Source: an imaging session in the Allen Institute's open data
# Motor cortex neurons that work in shifts, and a conditioned neuron that was mostly off duty

In this patch of mouse motor cortex, many neurons worked in shifts. A cell would stay almost quiet for many minutes, fire repeatedly for about two, and fall quiet again, while its neighbours kept schedules of their own. The minority that fired at a particular point in the trial generally kept that timing when they came back.

One neuron mattered more than the rest, because its activity was wired to a water spout. That cell was nearly quiet for most of the session, yet the mouse collected 161 rewards in 162 trials. When the cell did become strongly active, the reward rate fell by two thirds.

All of this comes from one session in one mouse. The measurements are of calcium, and whether healthy neurons generally behave this way is an open question.

## The circuit and the task

Layer 2/3 of motor cortex combines sensory input with signals about ongoing movement and passes the result to the deeper layers that command the body. It also changes with learning. A brain–computer interface probes that flexibility by making reward depend on one chosen cell, the conditioned neuron.

Each trial begins with the spout pulling away and a tone. Whenever the conditioned neuron's fluorescence exceeds a threshold, the spout steps towards the mouse, faster when the cell is brighter. If it arrives within 10 seconds, a lick releases water. The next trial starts only after the fluorescence has stayed below threshold for a fifth of a second. In other mice, conditioned neurons roughly doubled their trial activity within 40 trials, while most surrounding cells changed little (Daie and colleagues, 2026, a bioRxiv preprint).

Here, 181 neurons were imaged for 29 minutes of the task, 150 micrometres deep in the primary motor cortex of a five-month-old female. They presumably received their calcium indicator from injections made 100 days earlier. The records give neither the indicator, the cell type nor the day of training. The mouse seemed to know the routine, since it was already licking as the spout arrived on 86% of rewarded trials.

Activity is given as a percentage change from a cell's resting fluorescence. A transient is a rapid rise of at least 30% that stands clear of noise, and probably marks a burst of spikes. Of the 181 cells, 94 were active, with ten or more transients, and 43 were nearly silent, with two or fewer. The busiest tenth produced 41% of all transients.

## Two thirds of the active neurons fired in episodes

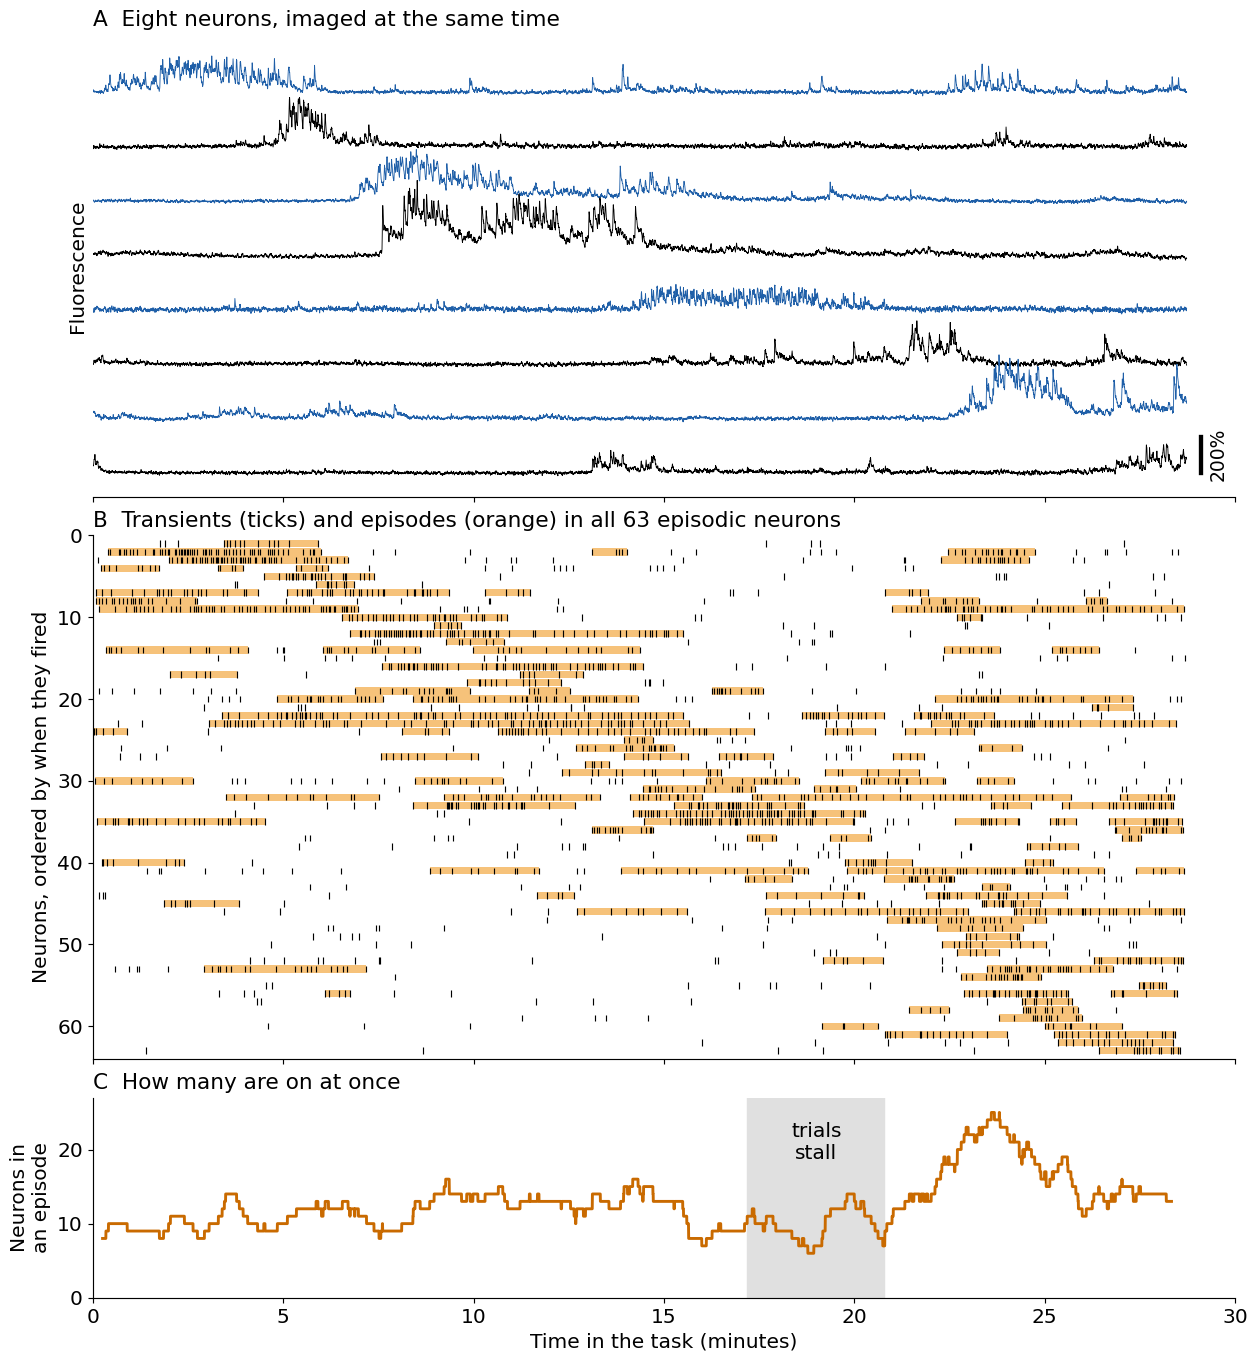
In 63 of the 94 active neurons, transients were bunched in time beyond what a random ordering of the trials would give. The typical active cell fitted half of its transients into its busiest five minutes, against a third expected by chance. After a transient, an episodic cell fired at more than twice its average rate for the next minute, and the excess faded within two to three minutes. The figure shows eight clear examples and then all 63. The diagonal comes from ordering the rows and does not imply a sequence.

An episode here means at least five transients with no gap longer than 45 seconds. There were 131, lasting a median of 128 seconds, or about a dozen trials, with the middle half between 75 and 201 seconds. Episodic cells spent 20% of their time in episodes and produced 82% of their transients there. These figures owe much to the definition, since randomly ordered trials still give runs of about 105 seconds that hold 66% of the transients. At a typical moment, 12 of the 63 were on.

This slow state governed a neuron's signal far more than the task did. A cell's average level in the two trials before and the two trials after predicted 38% of its variance in the trial between, for the median active cell. The figure for nearly silent cells was 8%. Lingering fluorescence contributes, but trials three to four away still predicted 23% in active cells. Tones, spout steps, licks and rewards together predicted about 1% on held-out trials, and 18% in the best cell.

Episodes did not open with an exceptional burst: the first transient was the same size as later ones. That argues against one giant calcium event switching the cell on, and fits a slow change in how easily the cell fires.

## Neurons mostly switched alone

When a neuron entered an episode, its fluorescence over the next minute was on average 46% of baseline higher than over the minute before. The surrounding mesh of axons and dendrites rose by 1%, and its three closest neighbours, judged by the background they shared, did not change. Episodes were therefore neither background signal leaking into the cell nor a wave passing through the tissue.

Across the field, the slow activity of two episodic neurons correlated at no more than 0.03 on average. The strongest shared pattern accounted for 20% of the slow variation, close to the 17% that independent cells would give. Arousal was not measured, but it should move many cells together and so is a poor explanation for most episodes.

A drifting focus is also unlikely. The field dimmed steadily by a third, but cells kept their relative brightness from start to finish (correlation 0.90). Nearly silent cells wandered over a range of about 20%, whereas episodic cells ranged over about 100%, switching at different times and often more than once.

Neurons were largely independent from second to second as well. With trial events and image movement discounted, the average pair correlated at 0.004. The exception was the small set of task-driven cells described next. They correlated at 0.04 with each other, compared with 0.01 among other cells of similar activity. They may share an input that reflects how vigorously the mouse moves on a given trial.

## A small minority marked the events of the trial

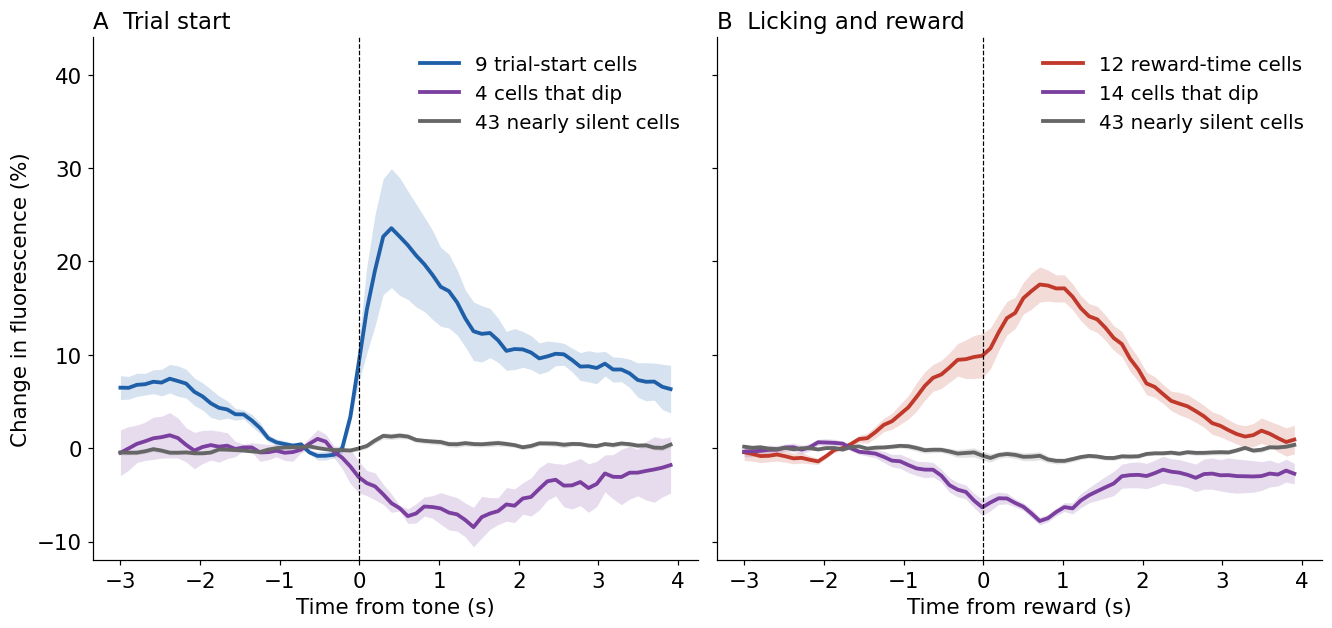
Nine neurons, 5% of the population, brightened by more than 8% at the start of the trial. Their median response was 12% and the largest was 56%. The three strongest were halfway to their peak within 80 milliseconds of the tone, and the group had begun rising just before it. Their trigger may have been the spout's withdrawal, which always came 0.18 seconds earlier and which the mouse could hear, feel or react to.

Twelve different neurons, 7%, brightened around reward, by a median of 17%. They began rising more than a second beforehand, as anticipatory licking began, and peaked just under a second afterwards. Bouts of licking that brought no water raised them about half as much. They probably follow mouth movements at least in part, so they need not signal reward itself. Both groups were the same size, with equally large responses, when chosen on half of the trials and measured on the rest.

Suppression was less common than it first appears. Seventy-two cells dimmed reliably at reward, but these included 18 of the 43 nearly silent cells, which had little activity to lose. Much of that small dimming is probably tissue movement during licking. Fourteen cells dipped by more than 5% at reward, and four did so at trial start, in some cases perhaps because an earlier response was fading. In the eight reward-dipping cells that could be compared across states, the dip was 13% during episodes and 3% outside them, a larger difference than their extra brightness explains. These cells probably do fire less as the mouse drinks, through either inhibition or loss of excitation.

Most active neurons had no clear place in the trial. Transients favoured a particular phase in only 24 of the 94, although a weak preference would be missed in cells that fired rarely.

## Returning neurons often kept their timing

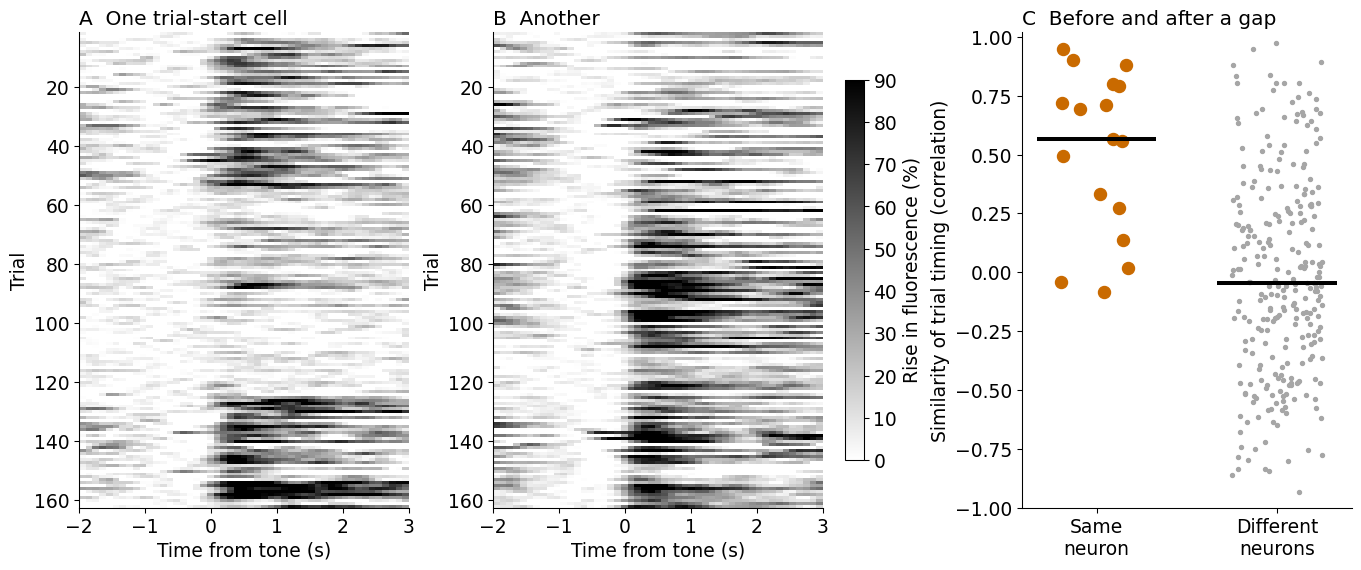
The trial-start cell in panel A answered with an average rise of 38% for the first seven minutes. Its response fell to 12% for the next thirteen and then returned at 51%. The lull began with a small shift in the image, when several other cells also switched, so a change of posture may have set it off. Lost focus is unlikely to explain it all, since the cell's resting brightness fell by only a fifth. The cell in panel B was responding strongly through much of that lull, so the trial-start signal was still reaching the circuit.

Seventeen neurons had well-sampled episodes on both sides of a gap of at least three minutes, with a median gap of eight. Their time courses through the trial, before and after the gap, correlated at a median of 0.56. Different neurons correlated at −0.05, and nearly silent cells, which should show mainly tissue movement, matched themselves at only 0.14. Ten of the 17 exceeded 0.5, while four showed almost no resemblance and may have had little trial timing to keep. In the cells that kept their timing, the same pattern persisted through the gap at roughly 30% of its strength.

These cells were thus turned down between episodes, and most were not reassigned. The simplest reading is that two things control a neuron's output. Stable connections set when in the trial it is driven, and a slower process sets how strongly it answers. That process could be a change in potassium currents, in inhibition aimed at the cell, or in how much calcium each spike admits. These are guesses that the recording cannot separate.

## The rewards did not require the conditioned neuron to fire

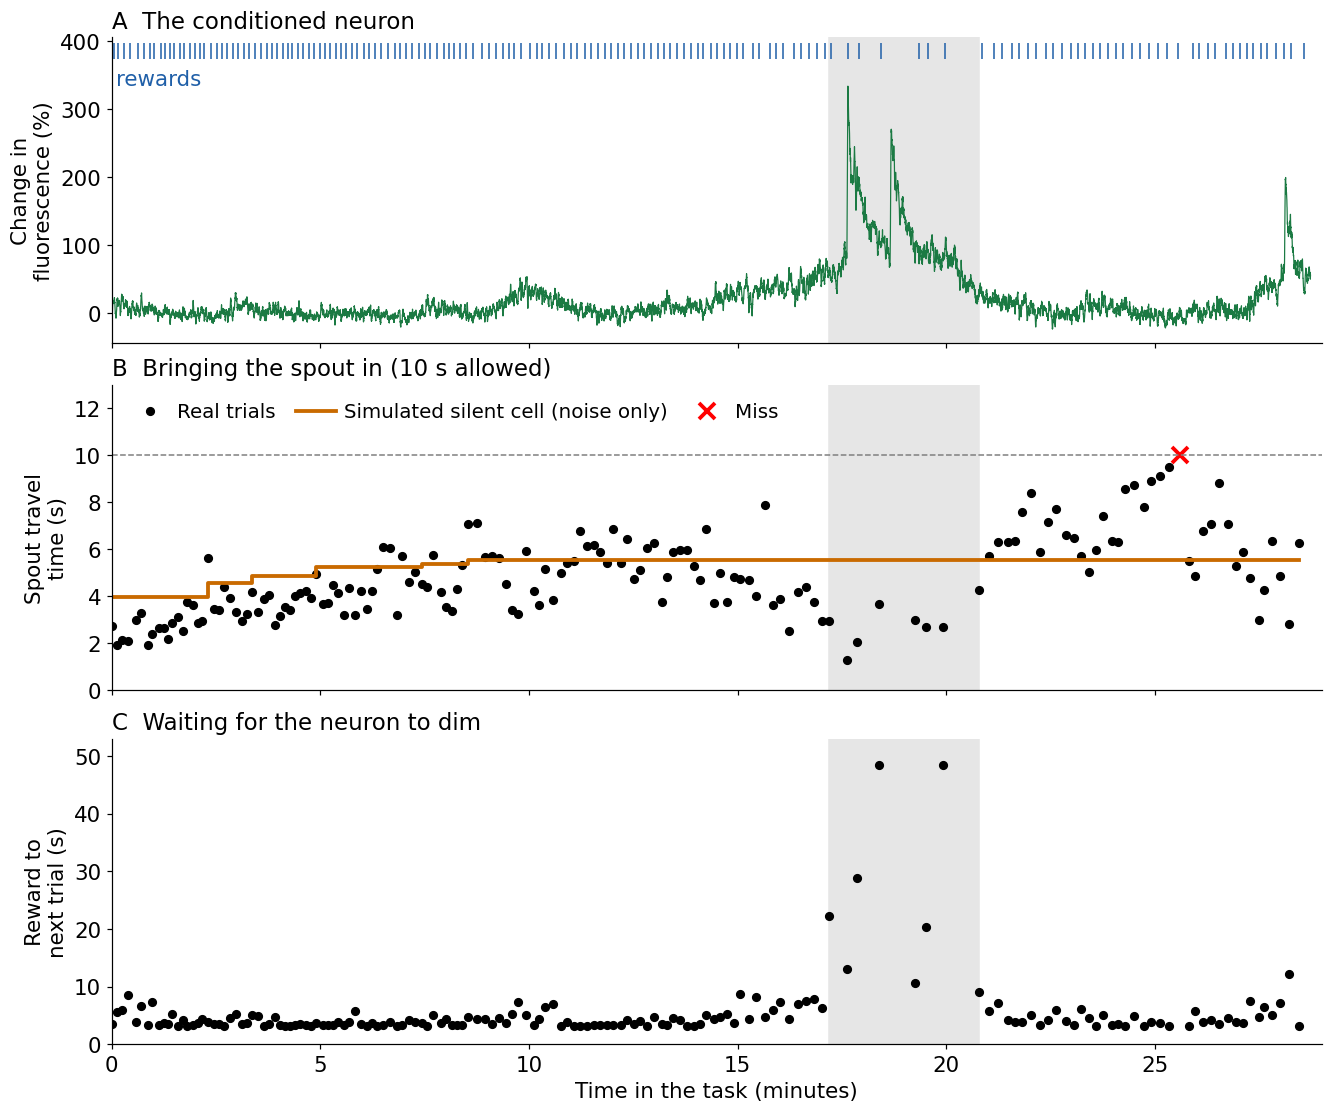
The conditioned neuron produced three clear transients in 29 minutes. The mouse had collected 116 rewards before the first. Until then the cell showed only slow swells, although smaller events may have been lost in noise. It brightened by 4% at trial start, at the upper end of the range of the nearly silent cells, and this did not grow over those 116 trials.

The spout moved anyway, because the threshold sat almost exactly at the cell's resting brightness. Over the first 14 minutes the noisy live signal was above threshold in 49% of frames, and those crossings advanced the spout. A simulated silent cell with the same noise and a constant resting brightness, driving the spout by a rule fitted to this session, succeeded on every trial. At the final difficulty setting it needed 5.5 seconds, and the real trials of minutes 9 to 14 took 5.6. The real signal also succeeded 97% of the time when replayed from arbitrary starting points, so its timing relative to the tone hardly mattered.

Slow changes in brightness did set the pace. At the final setting, and before any transient, the spout took 4.0 seconds during the cell's swells and 5.7 otherwise. The earliest trials took 2.7 seconds, where the simulated cell needed 4.0, largely because the live signal began a few percent brighter. Given that brightness, a silent cell needs about 3 seconds. Brain movement probably entered the live signal too, since it jumped by 10% at reward while the same cell, in images realigned afterwards, fell by 2%.

The task was made harder five times in the first nine minutes, by raising the brightness needed for full speed. Travel time roughly doubled, but the lower threshold never changed and the mouse kept winning. A 99% success rate here is therefore no evidence of learned control. One guess is that the circuit had almost no failures to correct. Another is that this particular cell was unhealthy.

## When the conditioned neuron came on, it cost the mouse water

From about minute 14 the conditioned neuron brightened slowly, reaching about 50% above rest while the tissue around it changed by 1%. Two large transients followed a minute apart, the first taking it to 340% above rest. It did not settle until about minute 21. This looks like the cell's own version of an episode.

The spout responded as designed. Over the seven trials shaded in the figure, median travel time fell from 5.6 to 2.7 seconds. But a new trial required the cell to dim, and it stayed bright. The median wait after reward grew from 3.6 to 22 seconds, and twice reached 48. Rewards fell from 6.1 to 1.9 per minute. The mouse had not given up, for it kept licking the empty spout during the waits. Daie and colleagues saw a mild form of this trade-off, with waits lengthening by about a second as conditioned neurons grew more active.

The cell's signal was unusually slow. Its transients took 2.7 to 7.4 seconds to fall by half and had tails lasting tens of seconds, whereas the typical active neuron fell by half in 1.0 second. It was also the third brightest cell at rest. Across active neurons, those that stood out more from their background decayed more slowly (rank correlation about 0.4), although brightness alone did not predict decay.

A heavy load of indicator, which binds calcium and prolongs its signal, is a plausible cause. Prolonged viral expression is known to widen and slow cortical calcium transients (Geng and colleagues, 2022, eLife). Sustained firing could also have contributed. Either way, the task wanted a brief burst and this cell supplied minutes of brightness, so its strongest activity was in effect penalised.

## After the stall, many neurons came on together

The clearest exception to the neurons' independence is visible at the bottom of the first figure. In the four minutes after trials resumed their normal pace, 35 episodes began, compared with 14 per four minutes earlier on. The number of cells on at once peaked at 25, twice the usual number. Independently timed cells would produce such a peak in fewer than one session in fifty. Between minutes 22 and 26, active cells produced 1.8 transients per minute, up from 1.2, and large transients increased at least as much. The rise was uneven: just over half of the active cells fired more, and five of them supplied nearly half of the extra transients.

This was also the hardest stretch of the task. The conditioned neuron was back at rest, and its live signal had sunk below threshold on average, probably because the whole field had dimmed. The spout took a median of 6.9 seconds to arrive, and the only miss occurred here. Licking did not increase, at 1.3 contacts per second compared with 1.6 before, and the background tissue did not brighten. One measure of image movement did rise, so the mouse may have been moving differently.

One guess is that scarcer, slower rewards prompted a broad signal, such as acetylcholine or noradrenaline, that made some neurons more likely to enter episodes. Greater physical effort could do the same. The surge happened once, so its link to the stall could be coincidence. It did not recruit the one neuron that could have sped up the spout.

## What this suggests about the circuit

In this session, superficial motor cortex carried a sparse, repeatable outline of the trial while the set of busy cells kept changing. The cells that drew the outline waxed and waned but mostly stayed. Of 16 that answered trial start or reward by more than 8% in the first third of the trials, 12 still did in the last third.

The turnover among busy cells may not depend on the task. Of 15 neurons that were busy during a short rest beforehand, seven were still busy at the start of the task. That is about the same share as carried over between similarly spaced stretches within it.

Slow activity is known elsewhere in cortex. Entorhinal neurons can form repeating sequences that last minutes, while some visual cortex neurons fluctuate slowly without forming such sequences (Gonzalo Cogno and colleagues, 2023, Nature). The cells here look more like the second case. Neurons active early tended to return late, but that tendency was too weak to establish a cycle.

The main doubt is whether the episodes are normal physiology or a result of long indicator expression. They were about as common among the dimmer active cells as among the brighter ones (70% and 64%), and returning cells often kept their trial timing. Both facts argue against a few overloaded, failing neurons, but neither excludes an effect on the whole population. Electrical recordings would settle whether spiking itself comes in shifts.

If it does, there is a consequence for learning. A neuron that seems a good choice during a few minutes of observation may be quiet by the time it is needed. And a neuron that grows more active over a few dozen trials may simply be starting its next shift.

